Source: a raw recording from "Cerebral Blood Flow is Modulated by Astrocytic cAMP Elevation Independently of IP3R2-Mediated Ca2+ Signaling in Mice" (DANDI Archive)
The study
Astrocytes wrap the brain's blood vessels. The authors ask whether raising astrocyte cAMP changes vessel diameter, and whether this needs calcium release through the IP3 receptor type 2 (IP3R2). In test mice, cortical astrocytes express bPAC, a bacterial enzyme that makes cAMP under blue light.

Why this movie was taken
It is one of many recordings, not chosen for what it shows, and may be uneventful. This is a control for the bPAC mice: male, 12 weeks, ketamine-xylazine anaesthesia. The file's strain field names an Itpr2 line; the caption says only control. Somatosensory cortex is seen from above by one-photon macroscope; albumin-mScarlet makes blood plasma bright. Left: fluorescence. Right: smoothed change from the first 18 s, black -5% to white +5%. Bright lines along both walls mean widening, dark lines narrowing; one of each means movement. Blue light: 18.9 to 19.9 s; dimming of all vessels then is light leak. The clip runs 0 to 119.2 s in 150 frames (0.8 s each, four raw frames averaged), an excerpt of a longer recording. Sideways shifts and broad brightness changes were corrected; slow, even vessel brightening can come from background bleaching. Scale not recorded.

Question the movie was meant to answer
In a control mouse, do surface vessels change diameter after a blue-light pulse, and if so which, when and in what direction?

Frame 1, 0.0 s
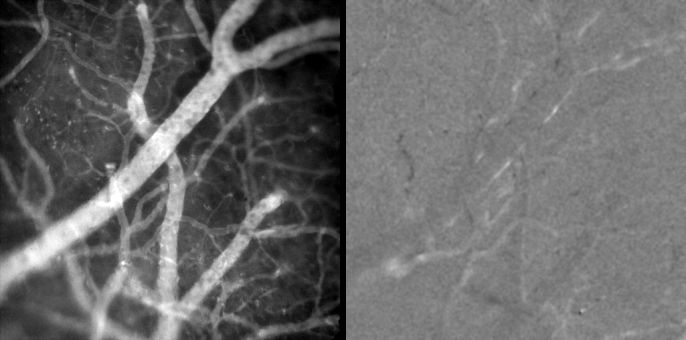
Blood vessels on the surface of the somatosensory cortex are being filmed, with albumin-mScarlet filling the plasma so that each lumen shows its width. A broad trunk fed by wide branches is probably a vein. Dark spots mottle it, but flowing blood cells would blur within one averaged sample, so the spots are more likely structures in or against the wall. Thinner vessels cross or run beside it, some probably arterioles, and several blunt ends likely mark where vessels dive into the cortex.

In such networks, smooth muscle tone sets arteriole diameter, while veins change more passively. Astrocyte endfeet wrap arterioles and capillaries and can influence that tone through released signals. The study asks whether astrocyte cAMP, raised by light-activated bPAC, changes diameter, and whether IP3R2 calcium release is needed. This mouse is a control, so the pulse at 18.9 s mainly tests light and spontaneous activity. Light alone can matter: in mice without light-sensitive proteins, blue light dilated surface arterioles but not veins (PMC5290324).

Before any light, small vessels already differ from their own 18 s average. The thin vessel winding below the trunk carries slightly more plasma signal and a capillary on the trunk's other side slightly less, probably from varying blood cell content. Short bright stretches line the trunk's walls, but its width matches its average, so small movement explains them better than widening.

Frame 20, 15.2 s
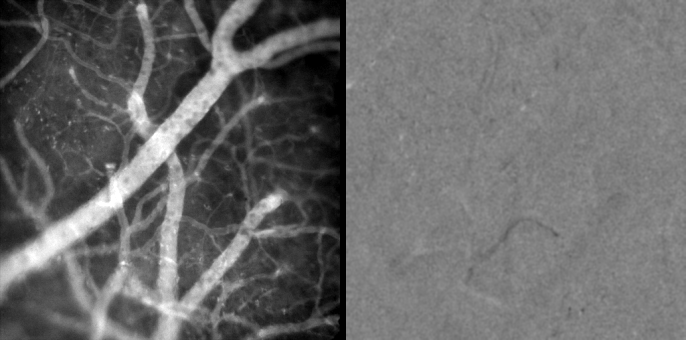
Two small vessels switch their plasma signal in opposite directions before any blue light. The thin winding vessel below the trunk, of unproven type, stays mostly at or above its 18 s average until 11.2 s, turns dark between 11.2 and 12.8 s, and has partly recovered now. The connected segment running down from it changes alongside. Its signal falls by about a tenth while its fitted width stays the same, so a smaller plasma share, with more blood cells in the branch, fits better than narrowing. A very slight narrowing blurred by the optics cannot be excluded.

A capillary on the trunk's other side does the reverse. It is darker than average until 5.6 s, brightens between 5.6 and 7.2 s and keeps the gain, again without a measurable width change. Blood cells and plasma divide unevenly where small vessels branch, and cells can pause in single capillaries, so local cell traffic is the likely cause in both.

These are single steps, not a rhythm. The trunk's early wall brightening has gone without a change in width. Any later response in small vessels must exceed such spontaneous steps.

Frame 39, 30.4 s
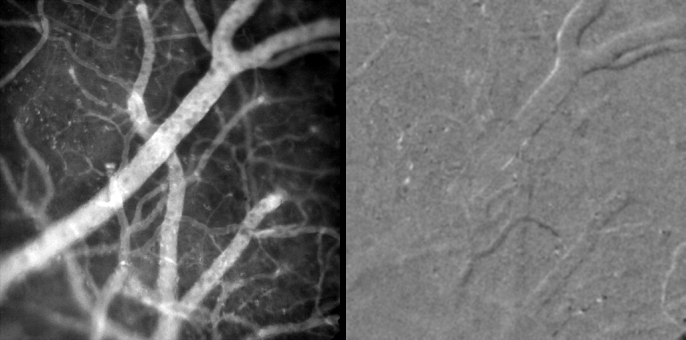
The large veins show no clear diameter response in the first 10 s after the pulse. The trunk brightens along one wall and darkens along the other, so it is shifting sideways, and its measured width stays within about 0.5% of baseline on average. Fragments of this pattern are present at 17.6 s, before the light. From about 26 s the trunk and the fork's side branch also swing in opposite directions from one sample to the next, so soft cortex is flexing locally. The bright spot in the fork at 25.6 and 28.0 s fades by 30.4 s as the edge signal extends up one branch, again favouring movement over widening.

The thin winding vessel stays darker than baseline, apart from brief near-recoveries at 18.4 and 23.2 s. Because this began before the pulse and its fitted width is unchanged, a continuing low plasma share fits better than a response to light. The capillary beyond the trunk also keeps its pre-pulse gain. A small looping vessel near the field's edge is bright now, but it was also bright at 11.2 and 16.0 s, so this is a spontaneous flicker.

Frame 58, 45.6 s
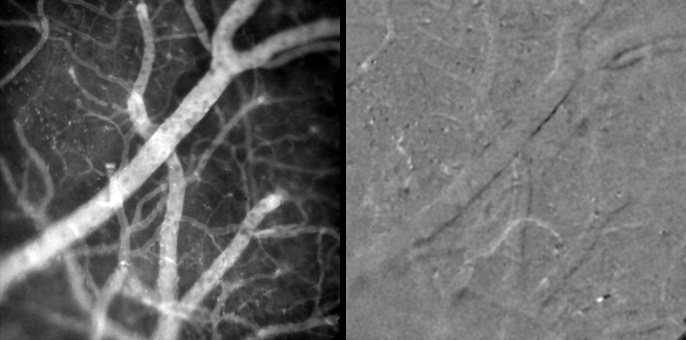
The thin winding vessel abruptly reverses about 26 s after the pulse. It stays darker than baseline to 44.0 s, is near baseline at 44.8 s and is bright along most of its visible length at 45.6 s, with the segment running down from it partly following. Its signal rises by roughly a quarter from the dark state while its fitted width does not increase. Relaxing smooth muscle should widen it, so a sudden rise in plasma share, as fewer blood cells enter the branch, is the better explanation. Because it also switched before the light, a delayed light response is not needed.

The trunk still shifts rather than widens. Its opposite-signed walls are strong at 32.8 and 40.8 s and weaker at 35.2 and 43.2 s, part of a sample-to-sample alternation lasting to about 44 s. Mice under ketamine-xylazine were kept at about 180 to 230 breaths per minute in one study (PMC8222234), which this sampling would alias, so breathing is a plausible driver. At 45.6 s the dark wall dominates, but the trunk's width remains within about 0.5% of baseline. The looping edge vessel's brightening had vanished by 32.8 s, so it was not lasting dilation.

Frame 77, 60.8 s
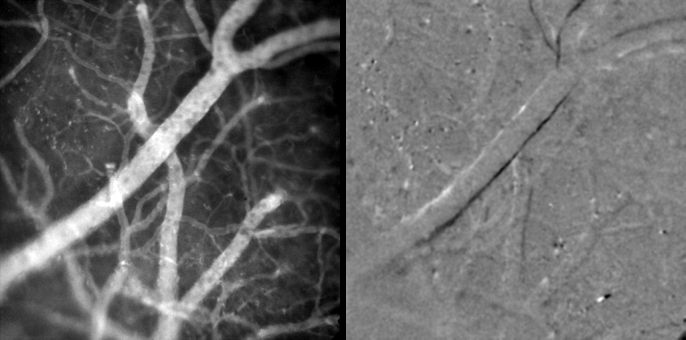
The thin winding vessel does not stay bright: its signal falls by more than half by 48.0 s, remains slightly raised to about 52 s and then returns near baseline through 60.8 s. So brief a change, without measurable widening, strengthens the reading of a passing plasma-rich stretch with fewer blood cells. Its earlier long darkening has also lifted, so nothing there resembles a lasting response to the pulse. The capillary beyond the trunk reaches its strongest plasma signal near 58 s and is falling by 60.8 s, independent of the winding vessel, as expected if each small branch has its own blood cell traffic.

The venous trunk keeps moving. Its walls regain opposite signs by 48.0 s and hold them, and the vertical vein below shows a leftward offset. The sample-to-sample flexing is weak for much of this interval and returns at 60.8 s, when the trunk's dark wall is strongest and the fork branches move in a different direction. This fits soft cortex deforming unevenly, probably with breathing or pulsation. The dark wall outweighs the bright one, but the trunk's measured width averages within about 0.5% of baseline, so no real narrowing is established.

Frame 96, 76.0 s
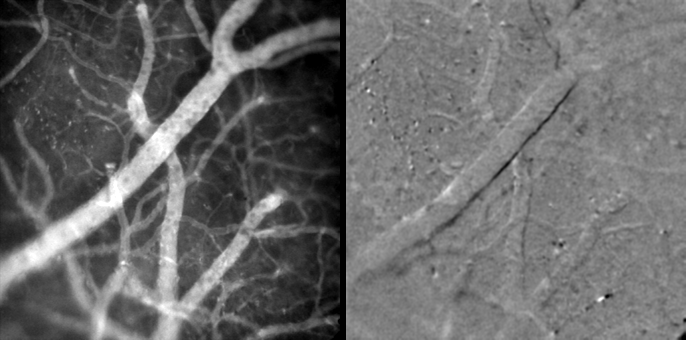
The large veins still show displacement more than a diameter change, almost a minute after the pulse. The trunk's lower wall stays dark, but its strength waxes and wanes: it weakens by 63.2 s, is strong at 65.6 and 68.8 s, weakens again by 73.6 s and is strong at 76.0 s. To about 72 s this is a sample-to-sample alternation, now strong in the opposite set of samples from that before 44 s. Such a slip in phase is expected of a body rhythm, probably breathing, that is not locked to the sampling. The outer walls at the fork strengthen and fade with it, and the vertical vein keeps its leftward offset.

The trunk's mean width is only about 0.5 to 0.7% below baseline, too little to separate narrowing from small changes in sharpness. The vein above the trunk brightens faintly along its lumen without widening, more probably from background bleaching than dilation. The thin winding vessel darkens briefly near 66 s and is slightly dark again now, within its earlier spontaneous range, while the capillary beyond the trunk loses much of its earlier gain.

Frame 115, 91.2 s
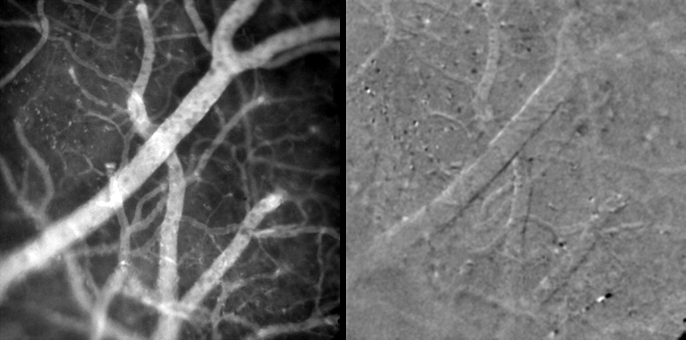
The venous trunk is still moving rather than changing calibre, more than a minute after the pulse. Its lower wall is dark at 80.8 s, fades by 86.4 s, returns at 88.8 s as the opposite wall becomes strongly bright, and is faint again at 91.2 s. The sample-to-sample alternation resumed at about 77.6 s, and these strong and weak views fall on its two phases. The bright wall now matches or exceeds the dark one and the trunk's mean width stays within about 0.6% of baseline, so no lasting narrowing is evident. The branches at the fork show strong paired edges at 88.8 s that are almost gone by 91.2 s, too quick and reversible for a sustained tone change and consistent with cortex driven by breathing or pulsation.

The thin winding vessel stays near or slightly below baseline, within its spontaneous range, once movement is allowed for. The vein above the trunk and several other small vessels are faintly brighter along their lumens, and that vein is no wider. Such a slow, shared rise fits background bleaching better than coordinated dilation, so no delayed light response is evident.

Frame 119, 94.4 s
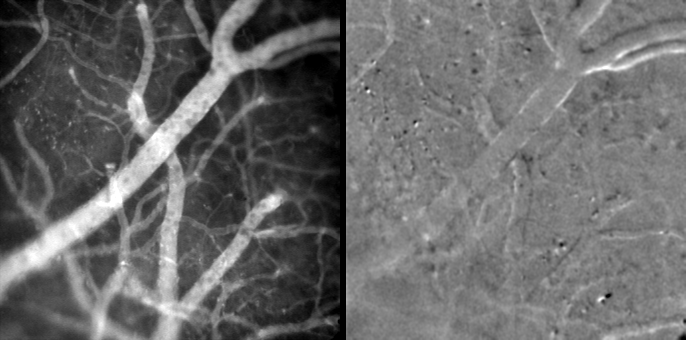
No vessel shows a lasting change in calibre at 94.4 s, although the picture changes abruptly. The venous trunk first follows the sample-to-sample alternation, its walls strong at 92.0 and 93.6 s and weak at 92.8 s, probably aliased breathing. At 94.4 s almost the whole field then jumps by the same amount in one direction, as a step of the image alignment would, so the near-disappearance of the trunk's edges is only partly tissue movement. The fork behaves differently because its own rocking nearly cancels the jump there. The side branch, already displaced downward at 93.6 s, therefore keeps its bright lower border.

Two of three stretches of trunk measure about 1% wider in this one sample, and both walls are faintly bright near the fork, but a single sample cannot establish widening. The vein above the trunk appears to lose lumen brightness, yet most of that loss disappears once the jump is allowed for, leaving the slow brightening intact. The thin winding vessel stays slightly below baseline, giving no sign of a delayed response to the pulse.

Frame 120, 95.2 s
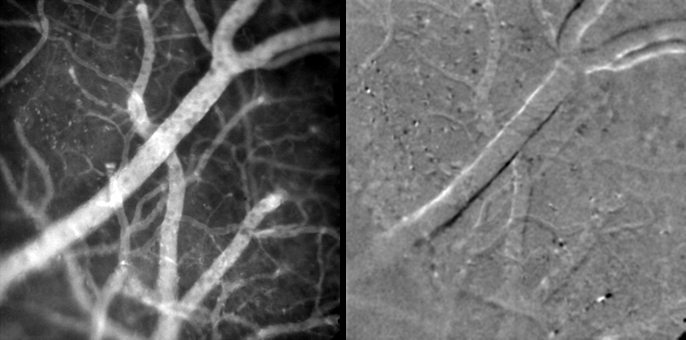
The venous trunk keeps its width as its strong wall signals reappear within 0.8 s. Its upper wall is bright and its lower wall dark along most of its length, in roughly equal measure, as expected of displacement. Part of this displacement is shared by the whole field, which has jumped back by the amount it moved at 94.4 s, so only the remainder is local movement of cortex. The short stretch near the fork where both walls were bright has taken on the same opposite-signed pattern, so it was not lasting widening.

That remainder is still uneven. The lower trunk moves further than the field as a whole, the upper fork branch swings rightward, and the side branch barely moves because its own rocking offsets the shared jump. Opposite shifts on either side of the fork suggest local stretching or rotation, probably driven by breathing or pulsation. Smooth muscle could hardly change tone this fast and reversibly.

The thin winding vessel shows faint paired edges without clear lumen filling, so it too is probably being moved, with no delayed light response evident.

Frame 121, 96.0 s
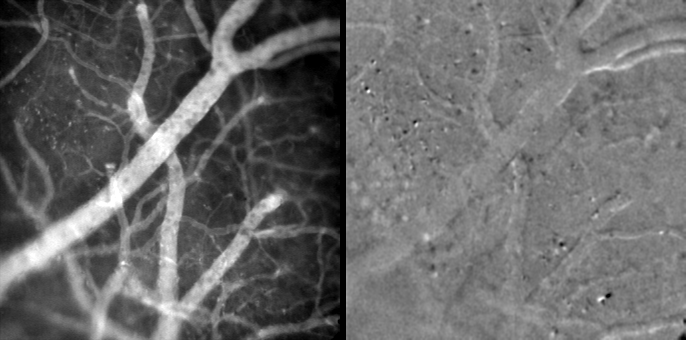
The venous trunk's width remains within about 1% of baseline about 76 s after the pulse, as both of its strong wall signals vanish together. The whole field has jumped again, as at 94.4 s, so alignment supplies part of this apparent return and local recoil of the cortex supplies the rest. Only a short dark stretch is left where the vertical vein meets the trunk. Real narrowing or widening should have left both walls dark or both bright once the displacement was gone, so a venous diameter change receives no support, although one too small for this contrast remains possible.

The upper fork branch loses most of its paired edges, while the side branch keeps a bright lower border because its own recoil is opposite to the shared jump. The vertical vein retains a weak leftward offset. Local recoil after a breath or pulse is probable. The thin winding vessel's paired edges also fade, supporting passive movement there and giving no sign of a delayed light response.

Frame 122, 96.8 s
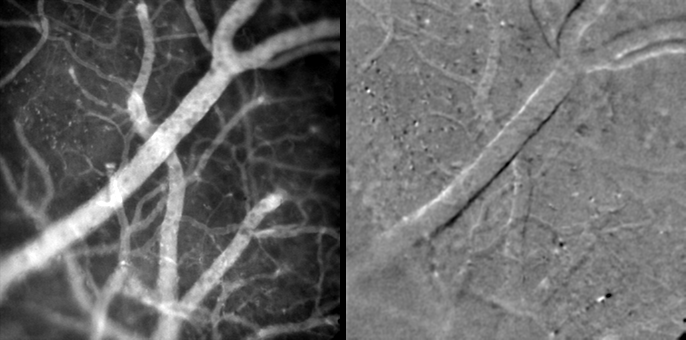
The venous trunk again looks displaced toward its upper side, without a visible change in width. Its upper wall is bright and its lower wall dark, about equally, over most of its length, nearly repeating 95.2 s, and its measured width is within about 0.5% of baseline. The whole field has jumped back once more, so much of the full swing seen in four successive samples comes from alignment switching between two positions. The smaller local part is cortex flexing in its earlier sample-to-sample rhythm, probably breathing.

That local part keeps its pattern: the upper fork branch regains its rightward shift, the lower trunk moves more than its surroundings, and the side branch holds its bright lower border because its own motion cancels the shared jump. The recurrence is as expected of soft cortex pushed repeatedly by a body rhythm, which may also be what tips the alignment from one position to the other.

The thin winding vessel regains faint paired edges along with the trunk, so it is probably carried passively, with no delayed light response.

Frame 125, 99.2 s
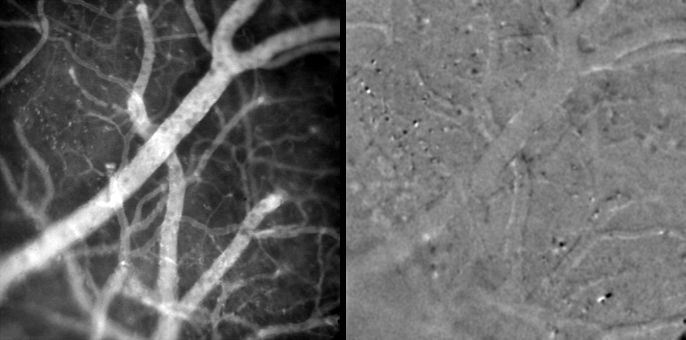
The cortex keeps rocking, and the venous trunk rides with it at unchanged width. Its opposite-signed walls weaken at 97.6 s, are strong again at 98.4 s and are nearly gone at 99.2 s, with its width still within about 0.5% of baseline. At 97.6 s the local rocking is in its weak phase but the field as a whole has not jumped, so the fork branches almost lose their edges while the trunk stays partly displaced. At 99.2 s the field does jump, as at 94.4 and 96.0 s, which makes the trunk's return look complete.

The local rocking has been strong in every second sample since about 77.6 s. A cycle of about 1.6 s, or faster breathing aliased by sparse sampling and only partly blurred by averaging, could produce it. The latter fits better, because breathing under this anaesthetic is expected to be several times faster.

The thin winding vessel stays slightly below baseline at 97.6 and 98.4 s and is near it at 99.2 s, and the right-hand small branches brighten only briefly, probably from movement or focus. No light-evoked diameter change is evident 80 s after the pulse.

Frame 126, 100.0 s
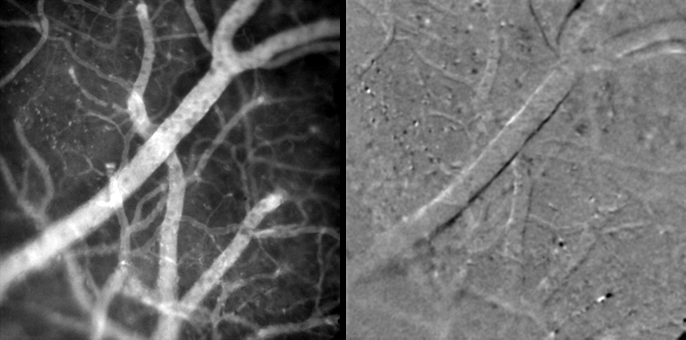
The venous trunk again shows a bright upper wall and a dark lower wall along most of its length, where both were nearly blank at 99.2 s, without a convincing change in width. The whole field has jumped back to its earlier position, which accounts for a large share of this swing, and local rocking of the cortex adds the rest. The upper fork branch's outer wall darkens again, fitting its earlier rightward shift, while the side branch keeps its bright lower border because its own motion offsets the jump. The cortex is therefore still deforming in the same uneven pattern.

This strong sample falls where the every-second-sample alternation predicts, supporting a regular rhythm, probably breathing. Alignment flipping cannot by itself explain the rocking, because different parts of the cortex move by different amounts and in opposite directions. The trunk's dark wall looks somewhat stronger than its bright one, but its measured width is less than 0.5% below baseline, so this is not evidence of lasting narrowing.

The thin winding vessel shows only faint edges, with no lumen-wide change that would suggest a delayed light response.

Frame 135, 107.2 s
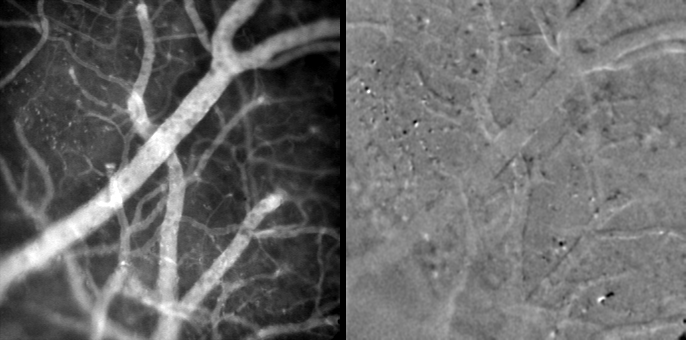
The venous trunk is carried along without a visible change in width, and its measured width at 107.2 s matches baseline. Its opposite-signed walls weaken at 100.8 s, stay moderate at 102.4 and 104.0 s, are strong at 104.8 s and nearly vanish by 107.2 s. No lasting bright or dark pair remains, again arguing against dilation or constriction. Up to 106.4 s the changes are local rocking on its every-second-sample beat, probably aliased breathing of varying depth. At 107.2 s the whole field jumps as well, by the same amount as at 94.4 s, so the apparent large excursion is partly an alignment step. The side branch again keeps its bright lower border through it, while the vertical vein keeps a weak leftward offset.

The segment running down from the thin winding vessel briefly fills with signal at 107.2 s, even when movement is allowed for, while the winding vessel itself stays near baseline. A passing plasma-rich stretch is likelier than dilation, as in the earlier switches of this branch. A fine vertical vessel below the fork is also faintly bright at 106.4 s. No delayed light response is evident.

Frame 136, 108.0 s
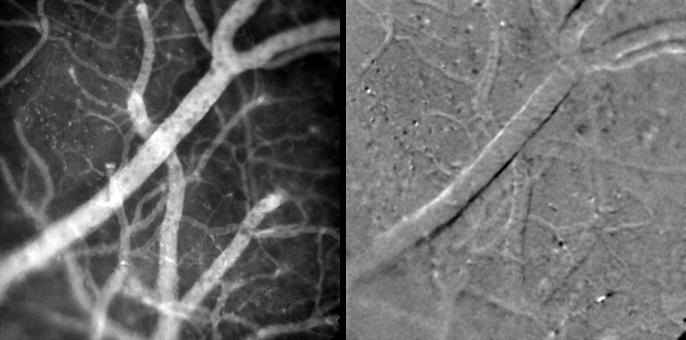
The venous trunk's width does not convincingly change as its upper wall turns bright and its lower wall dark along most of its length, after both were nearly blank at 107.2 s. The whole field has jumped back, and local rocking of the cortex adds to it. The dark wall is somewhat the stronger and the trunk measures 0.2 to 0.7% below baseline, but the match to baseline one sample earlier argues against sustained narrowing. The upper fork branch's outer wall darkens again, the vertical vein's leftward offset sharpens and the side branch keeps its bright lower border, so the cortex repeats its uneven deformation.

This strong sample again falls on the every-second-sample beat, supporting a regular driver, probably breathing aliased by sparse sampling.

Several fine vessels above the trunk become faintly brighter as the field shifts, which fits position or focus. The segment running down from the thin winding vessel loses much of its brightness from 107.2 s, and this loss remains when movement is allowed for, so a plasma-rich stretch has probably passed through. Neither needs smooth muscle relaxation, and no delayed light response is evident 88 s after the pulse.

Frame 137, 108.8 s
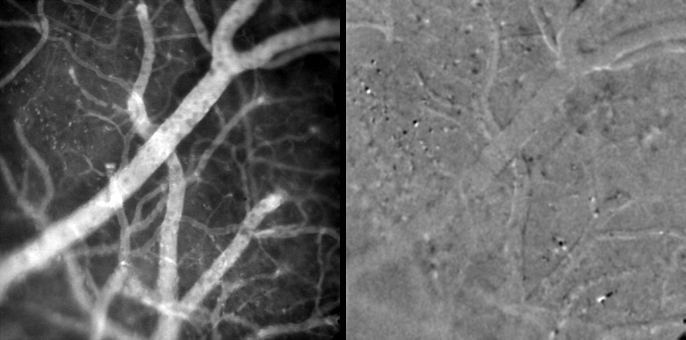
The venous trunk's width looks unchanged almost 90 s after the pulse, within about 0.2% of baseline, as both strong wall signals disappear together along nearly its whole length. The return combines another jump of the whole field, an alignment effect, with local recoil of the cortex. This weak sample falls where the every-second-sample alternation predicts, which again supports a regular driver such as breathing.

The recoil is uneven. The lower trunk moves more than twice as far as the shared jump, the upper fork branch loses its dark outer wall, and the side branch keeps a bright lower border because its own recoil runs opposite to the jump. The vertical vein keeps a weak leftward offset, and a small vessel beside the upper fork branch gains paired edges.

The fine vessels above the trunk exchange brightness again, and the small branch leaving the blunt-ended vein brightens beside a thin dark edge as its neighbours fade. Changes this quick, with paired edges, fit movement or focus better than smooth muscle relaxation, so no delayed light response is evident.

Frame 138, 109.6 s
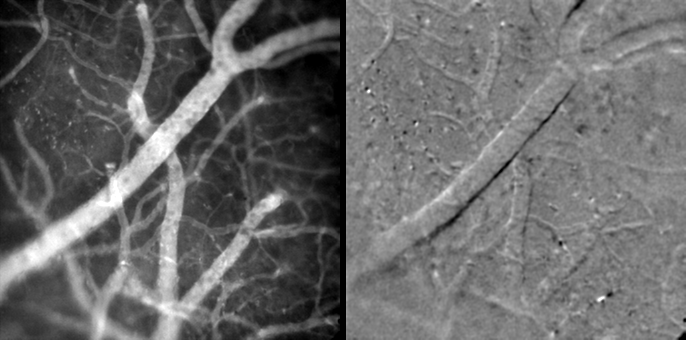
The venous trunk shows its displaced pattern once more, its upper wall turning bright and its lower wall dark along most of its length. The whole field has jumped back, so only part of this is local movement, but the strong sample falls where the every-second-sample beat predicts and breathing still fits that part best. The upper fork branch's outer wall darkens again and the vertical vein keeps its leftward offset, while the small vessel between it and the blunt-ended vein gains paired bright and dark edges, as expected of tissue carried along passively.

The trunk's dark wall again outweighs its bright one, as at 108.0 s, and the trunk measures 0.4 to 1% below baseline. Since the local rocking resumed at about 77.6 s, strong samples have averaged a few tenths of a percent narrower than weak ones. A compliant vein might narrow this slightly with each beat, for instance as breathing changes venous pressure, though unequal sharpness at the two walls could mimic it. Either way, the change reverses too fast to be smooth muscle tone or a lasting light response.

The fine vessels above the trunk brighten only faintly, within their earlier flicker.

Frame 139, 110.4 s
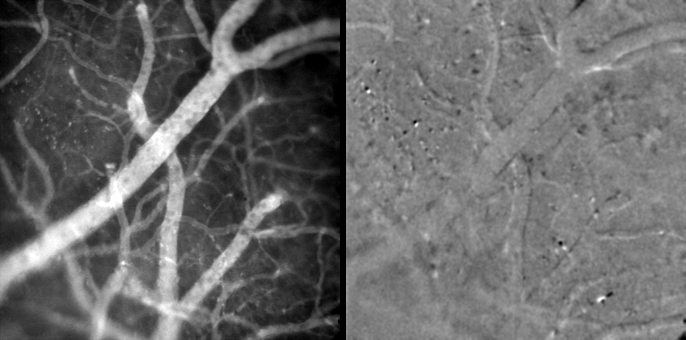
The venous trunk's displacement largely disappears, and its width is within about 0.4% of baseline about 90 s after the pulse. Both wall signals fade together, leaving only short, faint dark stretches near the junction with the vertical vein, much as at 108.8 s. The whole field has jumped again, which makes the recoil look more complete than the local movement alone. This weighs against sustained narrowing, but not against the very slight narrowing with each beat allowed at 109.6 s, because that would vanish along with the displacement. The weak sample again fits the every-second-sample alternation, probably aliased breathing.

The cortex recoils unevenly as before: the vertical vein keeps a weak leftward offset and the side branch a bright lower border, its own recoil offsetting the shared jump. The small branch leaving the blunt-ended vein switches from mostly bright to a dark line with a thin bright edge as the field moves, so it is being displaced sideways rather than constricting. The thin winding vessel shows no lumen-wide change, and no delayed light response is evident.

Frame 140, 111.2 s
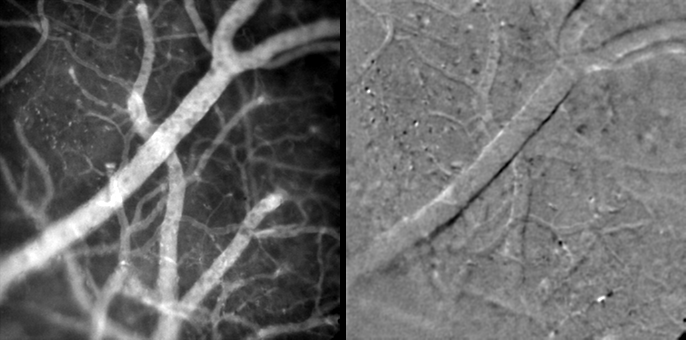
The venous trunk again carries a bright upper wall and a dark lower wall along most of its length, both fading toward its far end, so the displacement or sharpness varies along the vein. The whole field has jumped back, and the local part of the displacement again lands on the every-second-sample beat, still best explained by breathing aliased by sparse sampling. The upper fork branch's outer wall darkens and the vertical vein keeps its leftward offset, repeating the uneven deformation.

The dark wall outweighs the bright one, as at 108.0 and 109.6 s, and the trunk measures 0.2 to 0.9% below baseline. This recurring difference from the weak samples could be very slight narrowing with each beat or unequal edge sharpness, and the movie cannot separate them.

Fine vessels on both sides of the trunk brighten together, and the small branch leaving the blunt-ended vein loses its dark line. So quick a change across scattered vessels accompanies the field's jump and probably reflects position or focus, not smooth muscle relaxation, so no delayed light response is evident.

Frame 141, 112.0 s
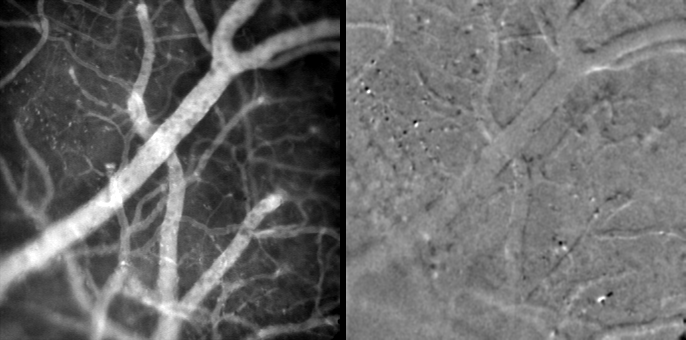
The venous trunk loses its bright upper wall and dark lower wall together, and its width stays within about 0.5% of baseline about 92 s after the pulse. The return again combines a jump of the whole field, from alignment, with local recoil of the cortex. Toward the fork, short stretches of both walls are faintly dark and the trunk measures about 0.5% narrow there. This could be a trace of local narrowing, but it is patchy and within the flicker between samples, so slight blurring or residual movement is at least as likely. The weak sample again fits the every-second-sample beat, probably aliased breathing.

The upper fork branch loses its dark outer wall, the side branch keeps its bright lower border as its recoil cancels the jump, and the vertical vein's leftward offset is weak. The blunt-ended vein instead gains a dark edge on one side and a faint bright one on the other, and its small branch carries a dark-bright pair, so both are displaced sideways.

Fine vessels that brightened at 111.2 s fade again, supporting position or focus over smooth muscle relaxation. No delayed light response is evident.

